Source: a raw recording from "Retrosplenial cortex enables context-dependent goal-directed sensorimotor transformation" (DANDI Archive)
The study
Thirsty head-fixed mice lick for water within 1 s of a 3 ms deflection of one whisker, rewarded only under one of two background noises that alternate every 20 trials; licking after a 10 ms tone is always rewarded. The authors ask how context changes the flow of cortical activity from sensation to movement.

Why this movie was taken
It is one of many sessions, not chosen for what it shows. Awake mouse PB176 (female, about P97) carries the red calcium indicator jRGECO1a (line inferred); brighter means more neuronal population calcium, but blood volume and movement also alter brightness. One widefield dF/F panel shows the left dorsal cortex through the skull: anterior right, lateral up, midline along the bottom. The top right corner is outside the brain. Approximate atlas positions (x from left, y from top, %): whisker S1 36,42; whisker S2 34,26; auditory 26,18; tongue/jaw M1 74,52; whisker M1/M2 70,81; retrosplenial 43,90. Pink noise plays (whisker not rewarded). Whisker 2.9 s, lick ~3.3 s, no water; tone 9.7 s, lick ~10.0 s, water; no-stimulus trial 19.7 s, no lick response. Each frame averages 15 raw frames (0.15 s); no haemodynamic or motion correction; single cells unresolved; greys -2.4 to +8.8%.

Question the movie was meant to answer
Where and when does cortical brightness change around each trial, and do the trials differ?

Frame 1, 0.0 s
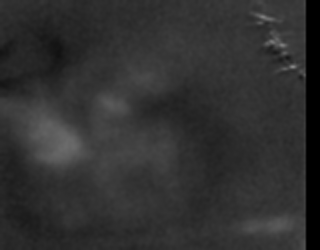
The left dorsal cortex of an awake, thirsty mouse is idling in spontaneous activity 2.9 s before its whisker is deflected. jRGECO1a brightens when spiking and synaptic input raise calcium in many neurons at once, so each patch reports a local population, and blood volume and movement add to it.

From other work, a whisker deflection reaches the whisker area of S1 through brainstem and thalamus, and S1 passes it to S2 and to whisker motor cortex. A tone enters through auditory cortex. Tongue and jaw motor cortex helps drive the lick. Pink noise now tells the mouse that the whisker earns no water while the tone still does, so the movie can show how far each signal travels toward movement.

The cortex is already uneven. The strongest activity is a broad posterior patch, behind whisker S1 and probably in visual cortex, though no visual stimulus is described. A smaller focus sits at whisker S1, with a fainter one just anterolateral to it, perhaps from spontaneous whisking or ongoing cortical fluctuation. Tongue/jaw motor cortex stays dim, giving no sign of licking. A thin frontal streak near the midline could be medial frontal activity or a vessel. The jagged marks at the anterolateral edge suggest slight movement rather than neural activity.

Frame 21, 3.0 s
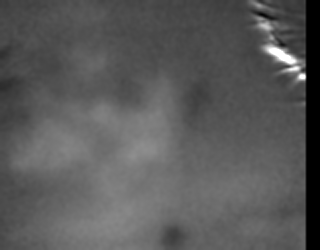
The cortex has just received the whisker deflection, about 0.1 s ago, and a faint paired response sits on a broad rise. Compact foci at whisker S1 and, lateral to it, whisker S2 come up together within one 0.15 s frame, as expected when S1 passes the signal on. Each stands only about 0.5% above its surroundings, and similar spots arise spontaneously, so one trial cannot prove a response. The larger gain spreads over central and posteromedial cortex toward retrosplenial cortex. Whisker motor cortex shares it, and tongue/jaw motor cortex has no distinct focus ahead of the lick at about 3.3 s.

The anterolateral edge flares abruptly, so the mouse probably startled or moved. Arousal, movement-related input and image shift may therefore be mixed with the sensory response.

Before the stimulus, spontaneous activity kept changing place. Posterior and medial cortex fell below the display floor at 0.6 s and was partly refilled 0.15 s later. A population anterior to whisker S1 went dark at 1.4 s and burst at 1.5 s, and a patch between the tongue/jaw and whisker motor areas followed at 1.7 s, consistent with spreading activity. Putative visual cortex then peaked at 2.4 s. The frontal midline streak stayed in place while fading, which favours a vessel.

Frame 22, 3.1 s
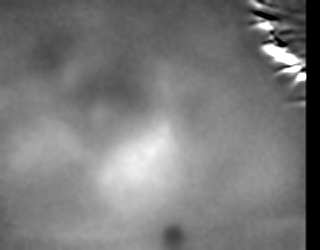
Within about a quarter of a second of the whisker deflection, and before the lick at about 3.3 s, a large population medial and anteromedial to whisker S1 becomes strongly active. By position this is probably limb and trunk sensorimotor cortex. It grows out of the weak central rise of the previous frame and is now the strongest cortical signal. The faint foci at whisker S1 and S2 gain nothing more above their surroundings, so this is not simply the whisker response spreading evenly.

The likeliest cause is body movement, such as a startle or postural adjustment, returning limb and trunk feedback alongside motor commands; the stronger flare at the anterolateral edge fits this. In a related whisker task, widespread activity before licking largely followed anticipatory movements (PMC8285666). A spontaneous wave remains possible. Blood volume usually changes more slowly, and the smooth, localized patch argues against image shift alone.

Frontal cortex rises diffusely, including whisker and tongue/jaw motor areas, with a broad faint patch farther anterior. This could reflect lick preparation or arousal, but the whole field brightens with it, so movement or blood may contribute, and tongue/jaw cortex shows no distinct focus.

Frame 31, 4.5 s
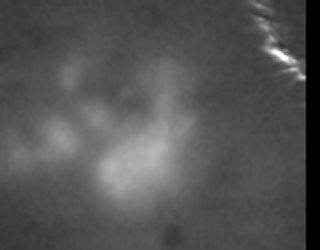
The cortex passes through a movement-related episode and then quiets. At about lick onset, 3.3 s, a compact population anterolateral to whisker S1 switches on. It lies between whisker S1 and tongue/jaw S1, so it is probably the nose and lip part of orofacial S1, responding to touch and stretch as the mouth moves. It blurs and fades over the next second. Tongue/jaw S1 and M1 rise somewhat more than the rest of the field around the lick, without a sharp focus, and soon decline.

The putative limb and trunk population is already strong at the lick, then surges again and peaks at 3.8–3.9 s, beyond the display limit. A single 3 ms deflection is unlikely to sustain this, and whisker S1 and S2 stay comparatively dim, so continuing body movement with its sensory feedback fits better; repeated changes at the anterolateral edge support it. By 4.5 s this patch has dropped sharply, suggesting firing has eased and calcium is being cleared.

Smaller posterior and posterolateral foci persist, probably ongoing spontaneous or association activity. The broad darkening elsewhere may include delayed blood-volume absorption as well as quieter neurons.

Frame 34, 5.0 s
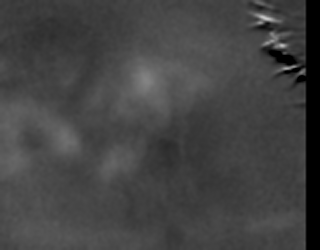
The putative limb and trunk population shuts down, ending the movement-related episode about 2 s after the whisker deflection. Its anterior part, probably forelimb cortex, falls fastest: still locally bright at 4.7 s, it is darker than its surroundings by 4.8 s, while a weak posterior remnant, perhaps hindlimb or trunk, persists at 5.0 s. Such a rapid loss implies that firing drops sharply as calcium is cleared. Falling below the surroundings could reflect suppressed activity or delayed blood-volume absorption.

As that patch fades, a small focus just anterolateral to whisker S1 emerges at 4.8 s and strengthens by 5.0 s, slightly behind the orofacial population active at lick onset. Another lick or orofacial movement could explain it, but none is reported here, so a spontaneous wave is equally possible. The anterolateral edge switches from bright to dark, indicating that the head or tissue shifted again.

Posterior cortex, probably visual, stays moderately active and reorganizes into a ring around a dim centre, consistent with ongoing spontaneous activity rather than a whisker response.

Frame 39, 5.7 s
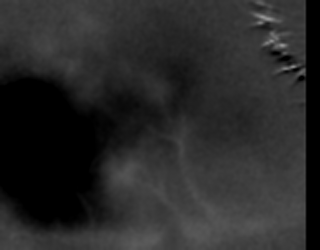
Posterior cortex, probably visual areas, collapses abruptly with no reported trial event to explain it. The darkening starts posteromedially at 5.1 s, deepens at 5.3 s and partly lifts at 5.4 s while a posterior band stays active. That band is lost by 5.6 s, and by 5.7 s the whole region lies below the display floor, so the depth is unknown. Such a fast, sharply bounded loss fits many neurons falling silent together, perhaps in a spontaneous down-state or through changed visual input. Blood absorption may contribute: branching vessels now stand out, though tissue dimming or a shift could also reveal them.

Earlier, the anterolateral focus strengthens and spreads into an arc reaching whisker S1 by 5.3 s, then fragments and fades by 5.6 s. This favours a travelling spontaneous wave, or orofacial movement, over a delayed whisker response. A weak medial patch, probably hindlimb or trunk cortex, persists beside the silent region, and retrosplenial cortex is spared, so the drop is not global.

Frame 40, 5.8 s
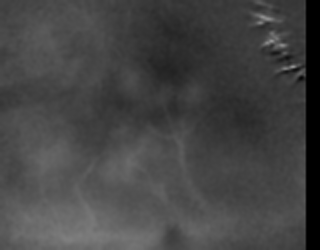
Posterior cortex, probably visual, recovers almost at once. The region that lay below the display floor at 5.7 s is back near the level of its surroundings at 5.8 s, with a weak patch at its centre and a brighter band along retrosplenial cortex. Calcium indicators rise quickly when many neurons fire together, so the likeliest cause is a synchronous return of firing that ends a brief silent state. No trial event is reported to trigger it.

The rebound is too fast for blood volume to explain most of the collapse, so that contribution now looks smaller than I suggested. The anterolateral edge barely changes, which argues against a tissue shift, though a passing optical shadow remains possible. The dimming and lifting since 5.1 s recurs every few tenths of a second. Bouts of 5 Hz oscillation are known in the visual and retrosplenial cortex of awake mice (PMC12894671), but one frame per 0.15 s cannot follow a rhythm above about 3 Hz, so the two cannot be matched.

Putative hindlimb or trunk cortex stays weakly active, and whisker and tongue/jaw areas remain quiet.

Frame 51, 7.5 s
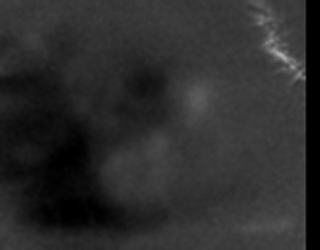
The cortex runs through a second episode resembling the one after the whisker deflection, but now with no reported trial event. Putative visual cortex dims again at 6.0 s and is active at 6.2 s, just as orofacial S1, anterolateral to whisker S1, falls below the display floor. By 6.5 s activity peaks just anterior to whisker S1, with a second frontal focus between tongue/jaw and whisker motor areas. Putative limb and trunk cortex then dominates at 6.6 s, separates into forelimb- and hindlimb-like foci by 6.9 s and largely fades by 7.2 s.

The edge pattern switches between 6.5 and 6.6 s, so spontaneous body movement with sensory feedback is likely; a travelling wave may contribute. The vessel outlines fade at the same switch, so displacement explains them better than the blood absorption I suggested.

Putative visual cortex, active at 7.2 s, collapses again by 7.5 s. Its recurrence without a trial event favours spontaneous silencing. A small focus persists at the tongue/jaw S1 position; no lick is reported, so this may be spontaneous or a small mouth movement.

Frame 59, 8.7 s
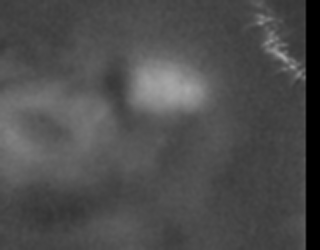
The cortex passes through moving islands of quiet that end in a local burst, about 1 s before the tone and with no reported trial event. At 7.7 s the silence leaves posteromedial cortex and reaches forward across whisker S1, then mostly lifts by 8.1 s. Two compact populations dim next: putative visual cortex falls below the display floor at 8.2 s, and orofacial S1, anterolateral to whisker S1, follows by 8.6 s. By 8.7 s the latter has become the strongest signal, reaching forward to tongue/jaw S1, and putative visual cortex has recovered as an active ring around a dimmer centre.

That reversal within about 0.15 s is too fast for blood volume, so synchronous firing after a brief silence is likely. Orofacial movement could contribute, but tongue/jaw M1 stays quiet. The edge pattern is steady throughout, arguing against tissue shift. The similar dark-to-bright sequence at 6.2–6.5 s therefore probably began spontaneously, rather than through the body movement I favoured.

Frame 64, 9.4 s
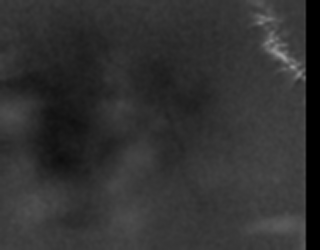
The orofacial S1 population peaks at 8.9 s and recruits frontal motor cortex, then activity drains from most of the cortex before the tone at 9.7 s. The frontal focus appears at 8.9 s just medial to the tongue/jaw M1 position, lies between tongue/jaw and whisker motor areas by 9.0 s, and is nearly gone by 9.3 s. Known reciprocal sensory-motor connections could link the pair, which resembles the 6.5 s pattern. This weakens my argument from a quiet tongue/jaw M1: orofacial movement remains possible, although the steady edge gives no sign of head movement.

As the sensory focus fades, a weak arc forms medial and posterior to it by 9.2 s, suggesting a spreading wave. Putative visual cortex fills its dim centre, peaks around 9.0–9.2 s and is mostly dark at 9.4 s, leaving a far-posterior remnant, so firing probably falls sharply there again. The tone will therefore meet a relatively quiet cortex. The frontal midline streak returns in place, still favouring a vessel.

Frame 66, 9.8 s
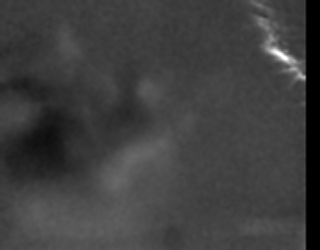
The cortex has just received the tone, about 0.1 s ago, and a weak, compact population switches on close to the auditory cortex position. That area was dark at 9.6 s, so its place and timing fit tone-evoked firing arriving through the auditory thalamus, though one trial cannot exclude a spontaneous fluctuation.

Activity also lifts broadly, most in posteromedial cortex toward retrosplenial cortex and in an arc over putative limb and trunk cortex, which was already weakly active before the tone. A small focus appears in orofacial S1, while whisker S1 and S2 show no paired foci like those after the deflection. The anterolateral edge flares as it did after the whisker deflection, so both stimuli probably evoke a shared startle, arousal or movement response, and image shift may contribute; in other mice, tones alone trigger whole-body twitches with whisking (PMC13326863). The auditory focus is the clearest difference between the trials so far.

Putative visual cortex was close to the display floor at 9.6 s, before the tone, and only partly recovers. Tongue/jaw M1 shows no distinct focus ahead of the lick at about 10.0 s.

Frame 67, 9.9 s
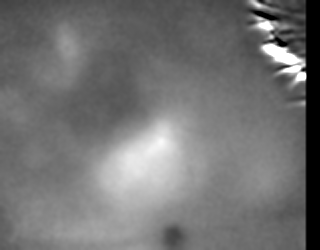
Within about a quarter of a second of the tone, and just before the lick at about 10.0 s, putative limb and trunk cortex becomes strongly active. The weak arc of the previous frame fills into one large population, brightest at its anterior end, probably forelimb cortex. The same region rose at the same delay after the whisker deflection, so this component does not depend on which sense was stimulated. Startle or body movement accompanying the lick is the likeliest cause, and the stronger anterolateral edge flare supports movement.

The auditory focus also strengthens and extends medially, making a tone-evoked response more convincing, while whisker S1 remains relatively dim. Frontal cortex rises diffusely with a broad faint anterior patch, as at 3.1 s, but tongue/jaw M1 shows no distinct focus. Since the mouse licked in both trials, the shared frontal rise could reflect lick preparation or arousal.

Putative visual cortex loses its dark pocket within 0.15 s, so its silence probably ends with the same widespread activation.

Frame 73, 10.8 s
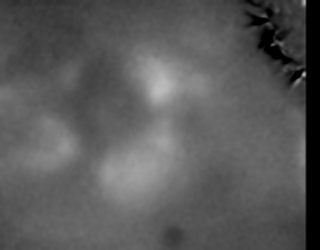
The rewarded lick carries the cortex from a widespread movement-related activation to more localized activity, probably orofacial. Putative limb and trunk cortex peaks beyond the display limit at 10.1 s, around lick onset, then wanes apart from a brief rebound at 10.5 s. Both trials make it strong within 0.4 s of the stimulus; the whisker trial then added a larger surge about 0.9 s after the deflection, probably a further movement. Frontal cortex also rises broadly, including tongue/jaw M1, but without a sharp focus, and fades by 10.8 s.

Orofacial S1 forms a distinct focus by 10.4 s, persists and is the strongest signal at 10.8 s. Touch and stretch during continued licking or drinking would explain it, though later licks are not reported and this site also activates spontaneously. In the unrewarded trial its focus appeared at lick onset and soon blurred.

The auditory focus is largely gone by 10.2 s, as expected for a 10 ms tone. Whisker S1 stays dim amid active neighbours, possibly through suppression. Putative visual cortex reactivates and becomes an arc. The edge darkens by 10.7 s, so displacement may contribute to the wider dimming.

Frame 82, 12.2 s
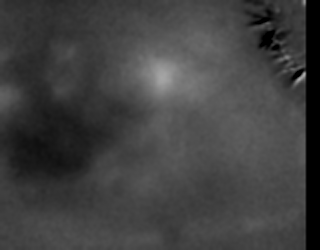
The cortex leaves its movement-related state but keeps one population engaged: orofacial S1, which strengthens to a peak at 11.4 s, drops by 11.7 s and is still the strongest focus at 12.2 s. Activity here for almost 2 s fits repeated touch and stretch around the mouth during drinking; after the unrewarded whisker lick, its focus blurred within about 1 s. Tongue/jaw S1 shares a weaker rise. No licks are reported here, and tongue/jaw M1 shows no distinct focus, so a spontaneous contribution remains possible.

Putative limb and trunk cortex fades, returns partly at 11.4–11.6 s and is nearly level with its surroundings by 12.0 s, suggesting that body movement is easing. Putative visual cortex then dims at 11.7 s, recovers by 12.0 s and collapses at 12.2 s, with the quiet reaching toward whisker S1. Similar collapses followed the two earlier limb and trunk episodes, at 5.7 and 7.5 s. Falling arousal may therefore favour synchronized silence, although the 8.2 and 9.6 s collapses lacked this lead-in.

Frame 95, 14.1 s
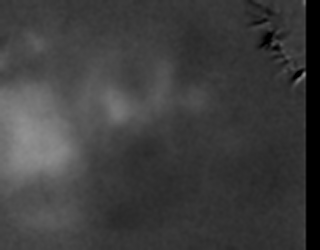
The cortex moves from activity probably linked to drinking into spontaneous, shifting activity about 4 s after the rewarded lick. Orofacial S1 is still strong at 12.4 s, with a weak extension toward limb and trunk cortex, but it fades by 12.8 s. Activity then re-forms slightly farther back at 13.2 s and broadens. By 13.8 s it is a hook whose brightest end lies at whisker S1, where a focus remains at 14.1 s. No whisker stimulus is reported, so a travelling wave along the face representation is likely, though self-generated whisking could contribute. Whisker S1 thus forms a clearer focus here than after the deflection, while frontal motor areas stay quiet.

Putative visual cortex alternates between silence and strong firing: it recovers by 12.8 s, is active at 13.2 s, collapses far posteriorly at 13.5 s and is the strongest signal at 14.1 s. The 13.5 s collapse follows no new limb and trunk episode, weakening the link I suggested. The edge pattern, nearly steady after 12.8 s, argues against tissue shift.

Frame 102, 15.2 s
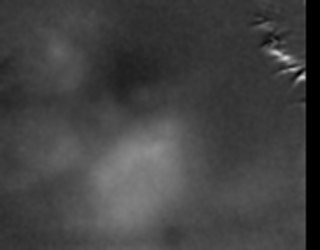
Putative limb and trunk cortex enters its fourth strong episode, and its second with no reported trial event, so neither stimulus nor reward is required. It is quiet at 14.7 s, brightens weakly around a small focus at 15.0 s, then fills into one large population by 15.2 s. The anterolateral edge flips at the same time, again pointing to spontaneous body movement with sensory feedback. The weak rise before the main flip could be motor preparation or arousal, although limbs can move without shifting the head. Putative whisker motor cortex lifts only faintly, and whisker S1 stays dim.

Before this, the whisker S1 focus fragments by 14.4 s and activity shifts forward by 14.7 s to patches that include tongue/jaw S1, fitting a travelling wave. Putative visual cortex loses its centre at 14.7 s and recovers as the silence moves posteromedially at 14.8 s, all before the edge flips. A small focus near auditory cortex persists without a tone. It stands out from its surroundings almost as strongly as the 9.9 s focus did, making that auditory response less certain.

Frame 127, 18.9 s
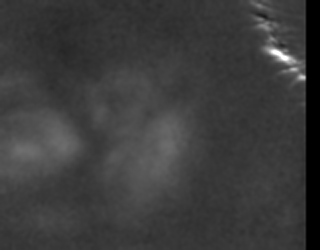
The cortex leaves the movement-related episode through a brief, nearly global rise, then runs a weaker limb and trunk episode shortly before the no-stimulus trial. Putative limb and trunk cortex peaks at 15.5 s and narrows to a small, probably hindlimb focus by 15.8 s, while visual and orofacial areas brighten. At 16.2–17.3 s orofacial S1 and tongue/jaw S1 form a bright pair, and whisker S1 peaks at 16.7 s, clearly brighter than after the deflection. Orofacial movement with whisking could engage all three, but no lick is reported and a spontaneous wave fits equally.

The whole field also lifts, then falls by 17.7 s while the edge stays similar, so displacement alone is unlikely; arousal-linked firing or changing blood volume is plausible. The bright midline band and vessel outlines disappear at 18.3 s as the edge changes, so displacement probably contributes to them, and retrosplenial firing cannot be assumed.

Putative visual cortex collapses at 17.7 s and is strongly active again by 18.9 s. Limb and trunk cortex rises at 18.3 s with the edge change, peaks at 18.5 s and fades only partly by 18.9 s, so the coming trial starts from an uneven baseline.

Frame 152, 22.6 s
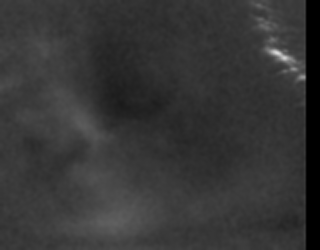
The cortex passes through the no-stimulus trial at 19.7 s without the limb and trunk episode seen after the whisker and tone. Putative limb and trunk cortex fades by 19.5 s and stays weak at 20.1 s, when that response was strong in both licking trials; the anterolateral edge shows no comparable flare. This supports startle, body movement or licking as its source, although such episodes also occurred outside trials.

Tongue/jaw S1 lights briefly at 19.8 s and whisker S1 at 20.0 s while far-posterior cortex goes dark. Posterior cortex then brightens broadly by 20.1 s, reaching the borders of whisker S1, and putative visual cortex fires strongly at 20.7 s as orofacial S1 dims. With no stimulus, spontaneous activity is likely. As it wanes, a retrosplenial band peaks at 21.5 s, perhaps through known visual–retrosplenial connections. The steady edge makes firing more plausible here than in the earlier midline band, though blood volume may contribute.

By 22.1 s, far-posterior cortex and orofacial S1 fall nearly silent while tongue/jaw S1 stays lit from 21.9 to 22.4 s. Putative visual cortex rebounds at 22.2 s; only a weak posterior arc and retrosplenial remnant persist at 22.6 s.

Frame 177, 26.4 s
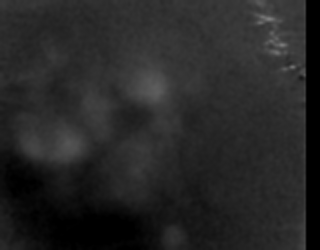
The cortex returns to spontaneous activity, with two weaker limb and trunk episodes each followed by silence elsewhere. Putative limb and trunk cortex rises at 22.8–23.1 s as the edge pattern changes, probably with body movement, and by 23.4 s posteromedial and visual cortex are dark. It rises again at 26.1 s, and at 26.3–26.4 s posteromedial cortex collapses and the whole field dims. The edge changes here too, so displacement or blood volume may contribute. Falling arousal after movement could link the two silences.

Another silence comes without such a lead-in. Scattered quiet pockets at 23.9 s become posteromedial darkness at 24.3 s and a hole behind and medial to whisker S1 by 24.6 s, while tongue/jaw S1 stays active. It settles on whisker S1 itself at 24.8 s and has refilled by 25.1 s, when small orofacial and frontal foci light and putative visual cortex is strong. The steady edge argues against displacement, so firing probably stops in neighbouring areas in turn, a local cortical state rather than a visual specialty.

At 25.8 s, whisker S1 joins a ring of activity around a dim centre in orofacial S1, which lights at 26.4 s as whisker S1 fades.

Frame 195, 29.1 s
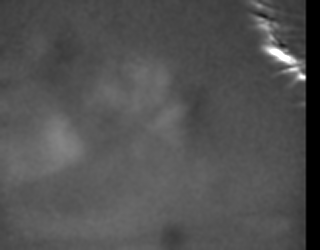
The cortex falls silent twice, then orofacial S1 rebounds as the strongest signal of this interval, with no reported trial event. By 26.9 s whisker S1 and neighbouring orofacial cortex are largely dark, while putative visual cortex keeps a compact focus; they partly refill by 27.3 s. At 27.6 s orofacial S1 dims again as putative visual and posteromedial cortex drop below the display floor. One frame later orofacial neurons fire strongly, with a weak arc behind whisker S1, and at 27.9 s a patch between tongue/jaw and whisker motor areas follows. The edge stays steady, so this repeats the silence, burst and frontal sequence of 8.6–9.0 s and favours a local cortical state that spreads forward, though orofacial movement remains possible.

The edge then changes at 28.1 s as activity becomes broad over medial limb and trunk cortex and the frontal patch lingers. Body movement probably contributes, but vessel outlines visible at 28.2 s point to displacement too. After dimming at 28.7 s, nearly the whole field lifts at 29.1 s with a strong edge flare. Movement or arousal is likely, but this uniform rise cannot be read as firing alone; only posterior cortex, probably visual, stands out clearly.

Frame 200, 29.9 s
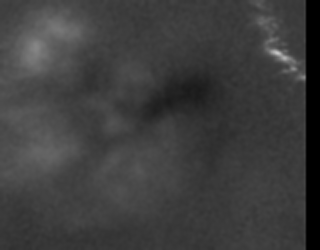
Putative limb and trunk cortex runs a brief, strong episode with no reported trial event. It is level with its surroundings at 29.1 s, fills almost at once by 29.3 s, stays high to 29.6 s, then drops at 29.7 s and is nearly gone by 29.9 s. The edge flare and field-wide lift came first, so spontaneous body movement with returning sensory feedback fits better than motor preparation, although indicator lag and 0.15 s averaging blur the order. The episode ends sooner than those around the licks, perhaps because the movement was shorter.

As it ends, a band of quiet opens at 29.7 s over tongue/jaw S1 and the adjoining orofacial S1. Its sharp, local dimming suggests a drop in firing, perhaps suppression or a down-state, while displacement or blood volume may contribute to the wider dimming as the edge flare weakens. By 29.9 s the strongest activity is a paired focus in posterolateral cortex, behind auditory cortex. No tone is reported, so it is probably spontaneous.

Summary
Neurons across the dorsal cortex fire in shifting local populations, and sensory input and movement add to this ongoing activity. After the whisker deflection at 2.9 s, faint foci appeared at whisker S1 and S2 on a broad rise. Putative limb and trunk cortex was strong by 3.1 s, surged again to a peak at 3.8–3.9 s and faded by 5.0 s. The tone at 9.7 s brought a weak focus near auditory cortex at 9.8 s, then the same limb and trunk population, which peaked at 10.1 s. Orofacial S1, between whisker S1 and tongue/jaw S1, stayed active until about 12.4 s, probably through touch and stretch during drinking. The no-stimulus trial at 19.7 s evoked no limb and trunk episode.

Similar episodes arose outside trials, strongly at 6.6, 15.2, 18.5 and 29.3 s and weakly at 23.0 and 26.1 s, with changes at the anterolateral edge that suggest body movement. Between them, posterior cortex, probably visual, repeatedly fell silent and recovered, as at 0.6, 5.7–5.8 and 27.6 s. Whisker S1 and its neighbours did so at 7.7, 24.6–24.8 and 26.9 s.

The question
Partly. Both licking trials share a broad rise within 0.15 s (3.0, 9.8 s), then strong putative limb and trunk activity with diffuse frontal brightening (3.1, 9.9 s). The whisker trial adds a faint whisker S1–S2 pair (3.0 s), appearing in one frame so that no order can be read, and a second limb and trunk surge (3.8 s). The tone trial adds a weak auditory focus (9.8–9.9 s) and a longer orofacial response (10.4–12.4 s). The no-stimulus trial lacks the shared response (20.1 s) and shows mainly posterior activity. No focal tongue/jaw M1 activation appears before a lick. The broad rise is not all calcium: a calcium-insensitive control mouse from this dataset also brightened across the field at a rewarded lick, though without a limb and trunk focus. With one trial each, uncorrected movement and blood signals, and no rewarded-context whisker trial, context effects cannot be judged.

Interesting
1. Putative visual cortex drops below the display floor and recovers within about 0.15 s (5.7–5.8 s), and whisker S1 joins similar silences at 7.7 and 24.8 s. This could be a local down-state in an awake mouse. Moderately sure, since recovery is too fast for blood volume and the calcium-insensitive control shows no such local silence, but an optical shadow is possible. Test: record local field potential and spikes while imaging, with a calcium-independent control wavelength in the same mouse.

2. Putative limb and trunk cortex dominates with or without a stimulus, usually as the edge pattern changes, so body movement may mask task signals. Fairly sure of the association, not the cause. Test: film the limbs and regress movement out; compare trials without movement.

3. Orofacial S1 goes dark, then bursts, and a frontal patch between tongue/jaw and whisker motor areas follows about 0.15 s after the burst begins (1.4–1.7, 6.2–6.5, 8.6–9.0, 27.6–27.9 s). This may be rebound firing spreading through sensory-motor connections, or unreported orofacial movement. Fairly sure of the sequence, low confidence in the cause. Test: film the tongue and jaw, and silence orofacial S1 optogenetically.

